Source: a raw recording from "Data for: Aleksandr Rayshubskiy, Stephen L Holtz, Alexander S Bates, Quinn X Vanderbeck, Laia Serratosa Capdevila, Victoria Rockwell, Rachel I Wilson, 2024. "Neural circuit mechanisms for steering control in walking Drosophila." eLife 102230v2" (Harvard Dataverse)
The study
The deposit holds 177 two-photon trials of the Drosophila central complex, from four experimental and four control flies. File names suggest GCaMP6f in E-PG compass neurons, with pump puffs (presumably ATP) meant to activate P-EN1 neurons through the P2X2 channel; controls lack the P-EN1 driver. All of this is inferred.

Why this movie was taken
It is one trial of that collection, not chosen for its content. The fly is inferred to be tethered on a ball; walking is not shown. Top: green is channel 1 (inferred GCaMP6f), magenta the red detector (source unknown). Bottom: green dF/F of the same field, black-red-yellow-white for 0 to 1.5, relative to each pixel's 20th percentile. There are 250 frames, 0.2421 s each, covering 0 to 60.5 s. Inferred puffs: 5.6, 14.5, 31.2 and 55.2 s; substance, dose and site are unrecorded. Each frame averages 3 volumes of 16 planes (nominal 5 µm step), so depths overlap. Data are smoothed, without motion correction, so brain movement can also change dF/F. The neuropil is unnamed (possibly the ellipsoid body seen obliquely); orientation and scale are unknown.

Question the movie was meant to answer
Does the green signal change over the trial, where, and does any change relate in time to the puffs?

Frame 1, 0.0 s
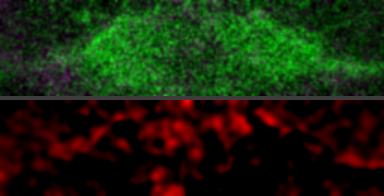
The tissue is probably the fly's compass: E-PG neurons tile the ellipsoid body, each with arbors in one wedge, and send axons to the protocerebral bridge. In other work, recurrent excitation, partly through P-EN neurons, and broad inhibition confine their activity to one "bump" that tracks heading. P-EN1 cells return from the bridge to wedges offset from those that drive them, so uneven left-right P-EN activity during turning rotates the bump. If the inferred design is right, ATP puffs will open P2X2 cation channels in P-EN1 cells and depolarise them, testing whether that input can create or relocate E-PG activity, which GCaMP6f would report as a calcium rise.

Now, before the first inferred puff at 5.6 s, the neuropil shows no convincing bump. GCaMP fluoresces across a broad arch, stronger in its two flanks than its middle, with a thin strand, probably neurites, leaving one flank. That pattern mixes sensor expression, neurite density and resting calcium, so it does not by itself reveal activity. The dF/F rises are weak, scattered patches, many over the dimmer middle and outside the arch, where photon noise inflates ratios. A modest bump could still be hidden, because depths are averaged together.

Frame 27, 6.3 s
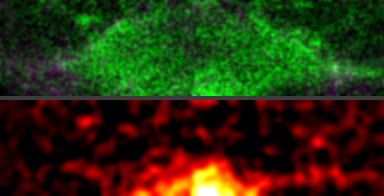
E-PG neurons probably have just gained a strong, local calcium rise, as expected if ATP-driven P-EN1 cells excite the wedges they target. GCaMP in the low middle of the arch is quiet in the frame that contains the inferred puff, clearly up one frame later at 5.8 s, and at its plateau by 6.1 to 6.3 s, where dF/F reaches the top of its range. The rise therefore takes about half a second. The field edge cuts the active spot off, hiding its full extent.

From about 3.6 s, the strand-side flank had held a weak, broad rise of about 20%, possibly a faint bump. It vanishes as the middle rises, while the opposite flank does not dim and brightens a little along its low inner edge. In other work, E-PG activity recruits broad inhibition, partly through Δ7 neurons in the bridge, so a new bump can suppress its rival; that may be happening here.

The arch and neurite strand stay nearly in place, which argues against large sideways movement, but a puff-induced depth shift could contribute. One response cannot exclude coincidental turning.

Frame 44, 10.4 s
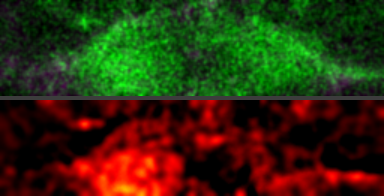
The E-PG neurons probably did not hold the puff-linked activity where it first appeared. GCaMP in the low middle falls by half in about 0.7 s, is low by 7.8 s and is at background by 8.3 s, so firing there probably largely stopped within a second or two. For about two seconds only a weak rise of roughly 10 to 20% is visible, in the flank opposite the neurite strand; it has gone by 10.0 s. Then, between 10.0 and 10.4 s, that same flank gains a broad calcium rise, weaker than the first but clear in raw fluorescence too.

In other work, the bump can persist through recurrent excitation, so it may have passed into wedges beyond the field edge and re-entered; it could also have collapsed and re-formed. No continuous travel from middle to flank is visible. At 4.8 s after the puff, direct ATP drive is an unlikely cause; turning or spontaneous dynamics are possible. The strand-side flank stayed quiet after the middle faded, so inhibition from that visible spot alone does not explain its silence. The strand's rise is probably mostly movement, because the arch shifts slightly toward the cut edge at the same moment.

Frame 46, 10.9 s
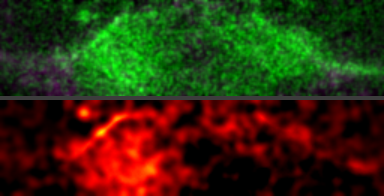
The E-PG arbors in the flank opposite the neurite strand probably stay active, so this looks like a sustained bump rather than a brief flash. Their calcium rise persists across the flank, is strongest near the field edge at 10.7 s, and is a little weaker and more even by 10.9 s. The low middle and the other flank show no comparable rise. In other work, recurrent excitation holds a bump while inhibition keeps other wedges quiet, which would fit, but half a second cannot show that it is stable.

The thin bright line that appears along this flank's outer border at 10.9 s is probably not a newly active neurite. The small bright spot outside the arch and the strand on the far side both shift the same way, so the brain has moved slightly and labelled tissue now covers pixels that are usually dim. That also favours movement for at least part of the strand's earlier rise. A shift this small does not easily explain the broad one-sided activity, although it may reshape its edges.

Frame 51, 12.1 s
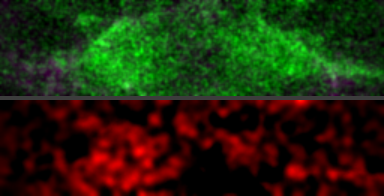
The E-PG arbors in the flank opposite the neurite strand probably fire less now, but this group has not clearly handed activity to other visible wedges. Their calcium rise drops most between 10.9 and 11.4 s, then stays weak and uneven to 12.1 s, still mostly in the same flank. The middle stays quiet, and the other flank has only scattered, flickering patches, so the bump seems to lose strength in place rather than rotate. The earlier idea of a sustained bump therefore holds for position but not for amplitude.

In other work, bump strength can vary with walking and turning, so slower movement by the fly could explain this, but behaviour is not shown.

The bright border and spot also lose their dF/F signal by 11.4 s, as the tissue moves back. The fall is probably not caused by that movement: the flank was about equally bright with the arch shifted toward the cut edge at 10.7 s and away from it at 10.9 s. With no new puff until 14.5 s, this looks like ongoing network dynamics.

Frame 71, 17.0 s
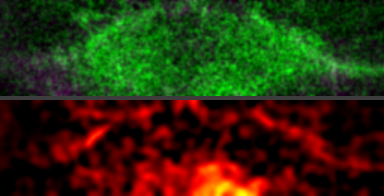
The E-PG neurons have now responded twice in the same place, strengthening the case that the puffs drive them, probably through P-EN1 cells. After the inferred 14.5 s puff, GCaMP is still quiet in the low middle at 14.6 s. By 15.3 s it is strong there, in two lobes reaching toward the flank opposite the neurite strand, and the field edge cuts both off. The lobe nearer that flank fades most, leaving one weaker patch at 17.0 s. This activity outlasts the first response, perhaps because recurrent excitation holds it, though lingering ATP could too.

Before the puff, that flank had surged again at 12.9 s, so the 12.1 s weakening was a dip in a fluctuating bump. It was nearly quiet by 14.6 s, before the middle visibly rose, so inhibition from the new activity is not needed to explain its loss. The thin rises along both outer borders at 17.0 s probably reflect slight movement, which cannot easily explain the broad central signal.

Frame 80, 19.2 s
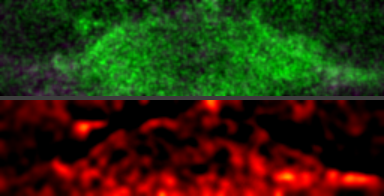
The E-PG neurons probably finish losing the puff-linked firing here, ending quickly a decline that was already under way. GCaMP in the low middle had fallen to about half its peak by 16.3 s; it is still about half-strength at 17.0 s, low by 17.5 s and near background by 17.7 s, in raw fluorescence too. The last step is about as fast as the sensor could report a stop in firing, so slow ATP clearance alone does not explain it easily; the network may have lost the bump or moved it into wedges beyond the field edge. No visible wedge takes it over. The labelled borders shift outward at 17.5 s, which should bring more tissue into view at the cut edge, so sideways movement does not easily explain the loss; a depth change could.

From then to 19.0 s, both flanks and the middle show only weak, changing patches. After the first puff, a flank became clearly active 4.8 s later; by 19.2 s, at 4.7 s after this one, no such flank bump has appeared.

At 19.2 s, the strand and nearby lower flank brighten while tissue above the arch darkens. The arch and strand have moved toward the cut edge, so this is probably mostly movement, not a new bump.

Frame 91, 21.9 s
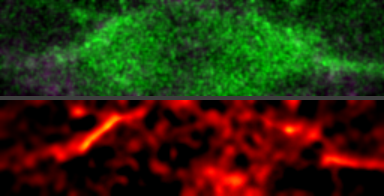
The E-PG neurons probably became active again without a new puff, first on one side of the arch and then on the other. From 19.4 s GCaMP surges near the cut edge of the flank opposite the neurite strand, peaks at 19.7 s in raw fluorescence too, fades over about half a second and is gone by 20.7 s. Labelled tissue jumps toward the cut edge and sideways at the same time, yet the rise in this flank remains when the arch is followed as it moves, so movement does not easily explain it; a depth change could add to it. It comes about 5 s after the second puff, much as this flank's first bump followed the first puff, but two cases cannot show a link.

From 20.4 s a second rise appears at the cut edge, between the low middle and the strand-side flank. It peaks at 21.1 s and is weaker from 21.6 s. The bump could have rotated through wedges beyond the edge, or one site could have faded as another formed; no continuous passage is visible.

This second rise begins about 6 s after the last puff, so ongoing dynamics or turning can probably activate wedges near the puff-linked site. That slightly weakens the case from location, though not from timing. The sharp border and strand signals at 21.9 s probably reflect tissue shifting away from the cut edge, which begins after the patch has already started to dim.

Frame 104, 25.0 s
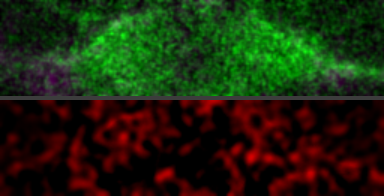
The E-PG neurons probably shift their weak activity from the low middle into the neighbouring strand-side flank, then lose any clear bump. The cut-edge patch weakens by 22.4 s. A broad, moderate calcium rise then fills that flank's interior at 22.8 to 23.3 s, while the opposite flank stays comparatively quiet. This order fits a bump rotating through adjacent wedges, which in other work occurs when unequal left-right P-EN drive accompanies turning. However, the steps are weak and no continuous path is visible, so one site may simply have faded as another formed.

The sharp border and strand signals, strong until 22.8 s, have largely subsided at 23.3 s while the interior rise remains broad. Sideways movement therefore does not easily explain that rise, though a depth change could. By 24.1 s the activity is diffuse, and by 25.0 s only scattered, noise-like patches remain. No puff occurs in this interval, so ongoing network dynamics or unseen turning are more likely causes than fresh ATP drive.

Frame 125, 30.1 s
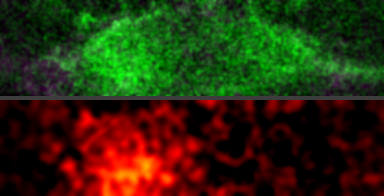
The E-PG neurons probably formed a new bump without a puff: at 30.1 s, about a second before the inferred 31.2 s puff, calcium is high across the flank opposite the neurite strand. From 25.0 to 28.4 s no clear bump was visible, apart from a brief, weak patch in the strand-side flank at 26.7 s. The new activity was absent from the flank's interior at 29.2 s, so it rose within about 0.9 s.

It peaks low in the flank, near the cut edge, and raw GCaMP fluorescence brightens there too, while the strand-side flank stays low, fitting local excitation with inhibition elsewhere. The sharp border signal at 29.2 s probably marks tissue movement just beforehand; a sideways shift cannot easily explain the broad interior rise, but a depth change could contribute.

This flank has surged before, so ongoing dynamics or unseen turning can produce rises as abrupt as the puff-linked ones. Response speed alone is therefore weak evidence for ATP drive.

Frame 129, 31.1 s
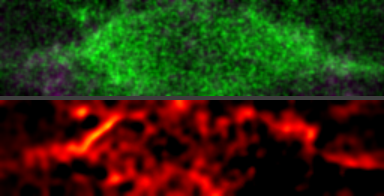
The E-PG neurons probably lose most of this bump before the inferred 31.2 s puff, so ATP is unlikely to cause the loss. Calcium in the flank opposite the neurite strand peaks at 30.4 s and falls by two thirds by 31.1 s, but its low inner edge, toward the middle, keeps about half its peak level. What survives therefore lies on the middle side of the flank. A bump rotating toward the middle while weakening would fit, as would collapse with uneven decay; no strong central bump appears.

The sharp rises along both outer borders and the strand grow as the interior fades, because the tissue is moving outward and away from the cut edge. Such a shift does not easily erase a broad interior signal, although a depth change could exaggerate the loss.

The network is therefore already changing as the puff approaches, and part of the bump is still active next to the middle, so a central rise now would be harder to credit to P-EN1 drive alone.

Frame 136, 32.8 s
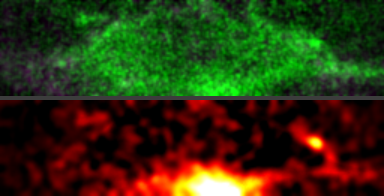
The E-PG neurons probably respond to a third puff in the same low-middle wedges, which strengthens the case for P-EN1 drive. At 31.3 s, just after the inferred 31.2 s puff, calcium there is still weak. By 31.6 s it rises along the cut edge from the flank opposite the neurite strand to the middle, and by 32.1 s it concentrates in the middle, with a smaller lobe toward that flank. It peaks around 32.1 to 32.3 s, above the dF/F range and clear in raw GCaMP. The flank lobe then fades and the core shrinks, but remains strong at 32.8 s.

The early spread could be the fading flank bump passing into the middle, or P-EN1 input building a new bump beside its remnants. As before the second puff, that flank had just weakened, so a natural rotation remains possible.

Most border signals subside by 32.8 s, when the tissue is back in place, while the centre stays bright, so sideways movement cannot easily explain it, though it may exaggerate the shrinkage. The upper strand-side border also stays bright then, so it probably carries real calcium, perhaps in neurites of the active cells.

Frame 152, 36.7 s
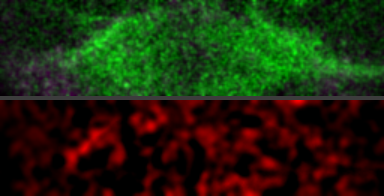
The E-PG neurons probably pass the puff-linked activity through neighbouring wedges as it weakens, the clearest sign yet of a bump rotating rather than being switched off in place. Calcium stays strong in the low middle at 33.5 s, broadens toward the strand-side flank at 34.0 s, and by 34.7 s centres closer to that flank with a tail running into it, while the side it left goes quiet. Raw GCaMP brightness moves the same way. The arch shows no matching sideways shift, so movement does not easily explain this drift.

By 35.5 s the activity is weak and spread into the flank; by 36.7 s only noise-like patches remain. In other work, uneven P-EN input during turning rotates the bump, so unseen turning or lopsided P-EN1 activation could do so here. This response lasts over 4 s and fades more gradually than the second, which fits recurrent excitation or lingering ATP, though part of the bump may have moved beyond the cut edge.

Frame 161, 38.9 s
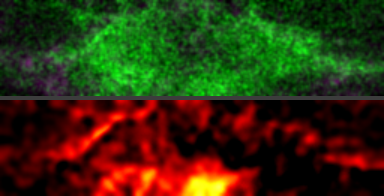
The E-PG neurons probably become strongly active in the low-middle wedges without a new puff, nearly 8 s after the last inferred one. Calcium shows no clear bump until 37.4 s. A weak patch forms at the cut edge by 37.9 s, persists to 38.4 s, then surges by 38.9 s, with a smaller, patchy lobe in the low flank opposite the neurite strand. Raw GCaMP brightens in both places.

The two lobes could be one broad bump partly beyond the field edge, or two groups briefly active before inhibition favours one. Recurrent excitation would suit the slow start and sudden growth; unseen turning or a bump entering from outside the field is also possible.

The border and strand signals mark tissue movement, but they were already clear at 38.1 s while the centre was weak, so a sideways shift does not easily explain the surge; a depth change could add to it.

These wedges can therefore also activate without a puff, so location alone is weak evidence for P-EN1 drive. This surge is nevertheless smaller than the three puff-timed rises, at about 95% above baseline against roughly 115 to 190%, so timing and size carry more weight.

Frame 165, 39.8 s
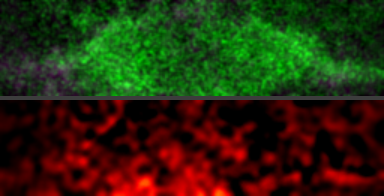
The E-PG neurons probably cannot hold this unprompted surge: firing in the low middle collapses first, and the neighbouring flank lobe follows more slowly. Calcium in the low middle halves between 38.9 and 39.1 s, in raw GCaMP too, while the lobe in the low flank opposite the neurite strand holds its level, leaving two lobes of similar strength by 39.4 to 39.6 s. By 39.8 s only a weaker, patchy band remains along the cut edge.

Because the lobes do not fall together, two partly independent groups fit at least as well as one broad bump losing drive, but neither clearly takes over. The strand-side flank stays quiet, so the bump does not visibly rotate that way as it did after the third puff, though it could have moved beyond the edge.

The border signals stay strong until 39.6 s, so sideways movement does not easily explain the early loss. Their collapse by 39.8 s shows that the tissue has shifted back toward the cut edge, which may exaggerate the final dimming. The first puff response was similarly brief, so duration does not separate puff-driven from spontaneous activity.

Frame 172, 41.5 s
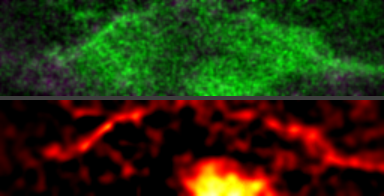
The E-PG neurons probably rebuild a strong bump in the low-middle wedges, about 10 s after the last inferred puff, so fresh ATP drive is unlikely. By 40.1 s calcium has faded in the low flank opposite the neurite strand, but a small patch survives in the middle at the cut edge. It stays weak until 40.8 s, then grows from 41.1 s into a broad, intense bump at 41.5 s that extends toward the strand side, with raw GCaMP brighter too. The opposite flank dims meanwhile. Recurrent excitation amplifying a surviving focus, with inhibition elsewhere, would fit; unseen turning could also supply the drive.

The middle has now outlasted the flank lobe, although it fell first, which suits two groups with separate fates better than one bump fading as a whole.

Border signals strengthen as well, so tissue is probably moving away from the cut edge and exposing activity hidden beyond it. The bump spreads much farther than the arch shifts, and stays strong when the arch is followed as it moves, making movement alone an unlikely explanation. It remains below the three puff-timed peaks.

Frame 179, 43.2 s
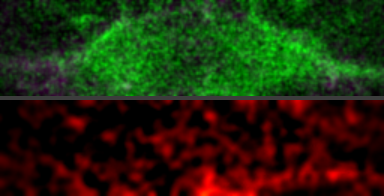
The E-PG neurons probably lose most of their drive in the low-middle wedges but keep firing weakly there, so this bump shrinks in place rather than rotating or switching off at once. Calcium falls fastest from 41.5 to 42.0 s, then declines more slowly, leaving a weak patch at the cut edge by 43.2 s; raw GCaMP dims there too. In other work, GCaMP6f signals decay within a few hundred milliseconds once firing stops, so the slow tail suggests continued firing, perhaps held by weakening recurrent excitation or fed by activity beyond the edge.

Neither flank takes over as the middle fades, so losing a strong bump, and presumably its inhibition, is not enough to start a rival. The faint band toward the strand side at 43.2 s is too weak to count as rotation.

The border signals largely disappear by 42.0 to 42.3 s, as the tissue moves back toward the cut edge. That movement accounts for only a modest part of the early fall, about a fifth of the 41.5 s peak, and less of the later decline, when the tissue is nearly still.

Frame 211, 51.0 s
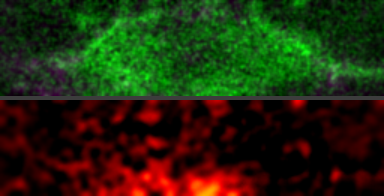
The E-PG neurons probably rebuild a bump in the low-middle wedges after a quiet spell, nearly 20 s after the last inferred puff, so ATP drive is unlikely. The earlier weak patch flickers on until about 45.4 s, so its decline was not smooth, then is nearly gone by 45.7 to 45.9 s. A faint calcium rise between the middle and the strand-side flank at 48.4 s lasts a single frame and is close to the noise, so for about four seconds no wedge in view holds a bump.

From 50.8 s, calcium rises in the low middle at the cut edge, and by 51.0 s it is clear there, with a broad lobe toward the flank opposite the strand; raw GCaMP is brighter too. The strand-side flank is now unusually quiet, fitting inhibition by the new bump. Because that flank was quiet for about two seconds beforehand, the bump did not visibly rotate out of it; it more probably formed in place or entered from beyond the edge.

The sharp border signal at 49.8 s probably marks movement; the tissue is back in place at 51.0 s, so a sideways shift does not easily explain the bump. Its peak, about 60% above baseline, is half that of the weakest puff-timed rise, so it shows that these wedges can reactivate unprompted without matching those responses.

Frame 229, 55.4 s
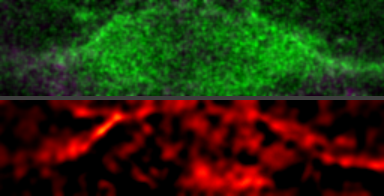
The E-PG neurons probably lose the low-middle bump within about a second, apart from a brief return, and become active toward the strand-side flank before the inferred 55.2 s puff. Low-middle calcium drops by 51.5 s and stays low to 52.0 s. The tissue is in place for most of that time, with only a momentary shift toward the cut edge at 51.8 s, so firing there probably did fall. A rebound at 52.5 s peaks for one frame, with the tissue shifted the other way, so movement may exaggerate it. Only weak, variable activity remains to 53.9 s, without visible rotation.

By 54.4 to 54.7 s calcium rises low in the strand-side flank, and raw GCaMP brightens there too, although the broad band beside the strand probably reflects tissue movement. It is largely gone by 55.2 s.

At 55.4 s, in the first frame after the puff, a moderate patch spans the low middle and its strand-facing side. Both borders have moved outward, which could expose activity from beyond the cut edge. After the third puff, a clear rise was not yet visible this early, so fresh P-EN1 drive cannot yet be claimed here.

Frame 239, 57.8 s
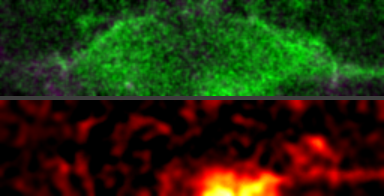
The E-PG neurons probably respond to the fourth puff with strong firing in the same low-middle wedges, now a rise within about a second of all four inferred puffs. Calcium exceeds the dF/F range by 55.9 s, is broadest around 56.1 s and stays high at 56.6 s, with raw GCaMP clearly brighter too. That repeated timing fits P-EN1 drive better than chance, although the wedges were already weakly active at 55.4 s and have surged without puffs, less strongly.

From 57.1 s the response weakens and its weight leans toward the strand side, with two lobes by 57.8 s. This resembles the drift after the third puff and would fit a bump starting to rotate, but the arch also shifts slightly that way and toward the cut edge, which may hide part of the bump. The upper strand-side border stays bright after the opposite border fades and the tissue has returned, and it brightened in the same way beside the third response. It therefore probably carries real calcium, perhaps in neurites of the active E-PG cells, rather than movement alone.

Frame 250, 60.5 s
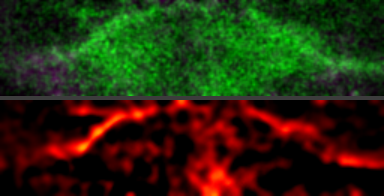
The E-PG neurons probably taper their firing in the low-middle wedges rather than pass it into the strand-side flank. The two lobes merge into one strong core by 58.3 s. Calcium then falls stepwise, in raw GCaMP too, leaving a weak band at the cut edge by 59.5 s. This is slower than sensor decay alone would give, so weakening recurrent excitation or lingering ATP may sustain some firing. The remnant lies nearer the middle and the flank's interior never fills, so my 57.8 s suggestion of an incipient rotation now looks wrong.

At 60.5 s the central patch strengthens slightly, but both borders and the strand have shifted away from the cut edge, so movement probably just exposes activity from beyond it.

Across the trial, all four inferred puffs were followed within about a second by low-middle activity, as P-EN1 drive predicts, and each response peaked higher than any unprompted surge in the same wedges. Coincidence is therefore unlikely, but one trial cannot show that P-EN1 cells carry the effect; control flies and walking records are needed.

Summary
The tissue is probably the fly's compass. In other work, recurrent excitation and broad inhibition confine E-PG activity to one bump, which uneven P-EN input rotates (PMC5440168). Here the E-PG neurons began without a convincing bump (0.0 s). Calcium rose in the low-middle wedges within about 0.7 s of each inferred puff, and peaked about 115 to 190% above baseline: by 6.3, 15.3 and 32.3 s, and from moderate activity at 55.4 s to a peak at 56.1 s. The first response faded by 8.3 s, the second fell stepwise and was gone by 17.7 s, the third drifted into the strand-side flank by 34.7 s, and the fourth tapered by 59.5 s.

Between puffs, activity appeared in the flank opposite the strand (10.4, 12.9, 19.7, 30.1 s), more weakly in the strand-side flank (about 23 s), and in the low middle (strongly at 38.9 and 41.5 s, moderately at 51.0 s). One region usually dominated, fitting a bump with inhibition elsewhere, but quiet spells, such as 25.0, 36.7 and 46 to 50 s, suggest that the bump weakened or left the field.

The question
Yes for change and timing; not proven for cause. The green signal changes repeatedly, mostly in the low middle at the cut edge and in the two flanks. All four inferred puffs precede a low-middle rise (6.3, 15.3, 32.3 and 56.1 s), as P-EN1 drive predicts. Randomly placed puff times never reproduce so consistent a rise, and each puff-timed peak exceeds the largest unprompted one (about 95% at 38.9 s, 90% at 41.5 s). In another experimental fly, a spot at the same cut edge also rises after all four puffs; in one trial from each of two control flies without the P-EN1 driver, no place rises consistently after puffs, although one of them shows a vigorous moving signal. These few trials support P-EN1 drive but are not a full test. Flank activity was already changing before the third puff, and weak activity preceded the clear fourth rise. The thin border signals at 31.1, 41.5 and 60.5 s are mostly movement; the central rises remain when the arch is followed as it moves, although depth shifts remain possible. Puff identity and times are inferred.

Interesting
1. Strong unprompted surges centred on the low middle appear only after the third puff; earlier ones favoured the flanks or the edge beside the middle. Repeated drive may have biased the network toward these wedges, or the fly may simply have kept one heading. Confidence is low. Test: record long baselines before and after puffs, with heading, in experimental and control flies.

2. Puff-linked activity ended differently: the first, second and fourth responses faded in place, over about one to four seconds, while the third drifted through neighbouring wedges. Turning or the network's state at the puff may decide its fate; the third puff was the one that arrived with a flank bump still fading beside the middle. I am fairly sure of the differences, not the cause. Test: image the whole ring with walking records, and repeat identical puffs at different bump positions and turning speeds.

3. Border signals mix two things. Most come and go as the brain shifts toward and away from the cut edge, which may reflect walking effort. But the upper strand-side border brightens with the low-middle wedges even when the tissue is in place (32.8, 57.1 s), so it may hold neurites of the same active E-PG cells. Movement is clear; the walking link and the neurite identity are guesses. Test: correlate registered displacement with ball speed using a calcium-insensitive label, and trace that border in single labelled cells.

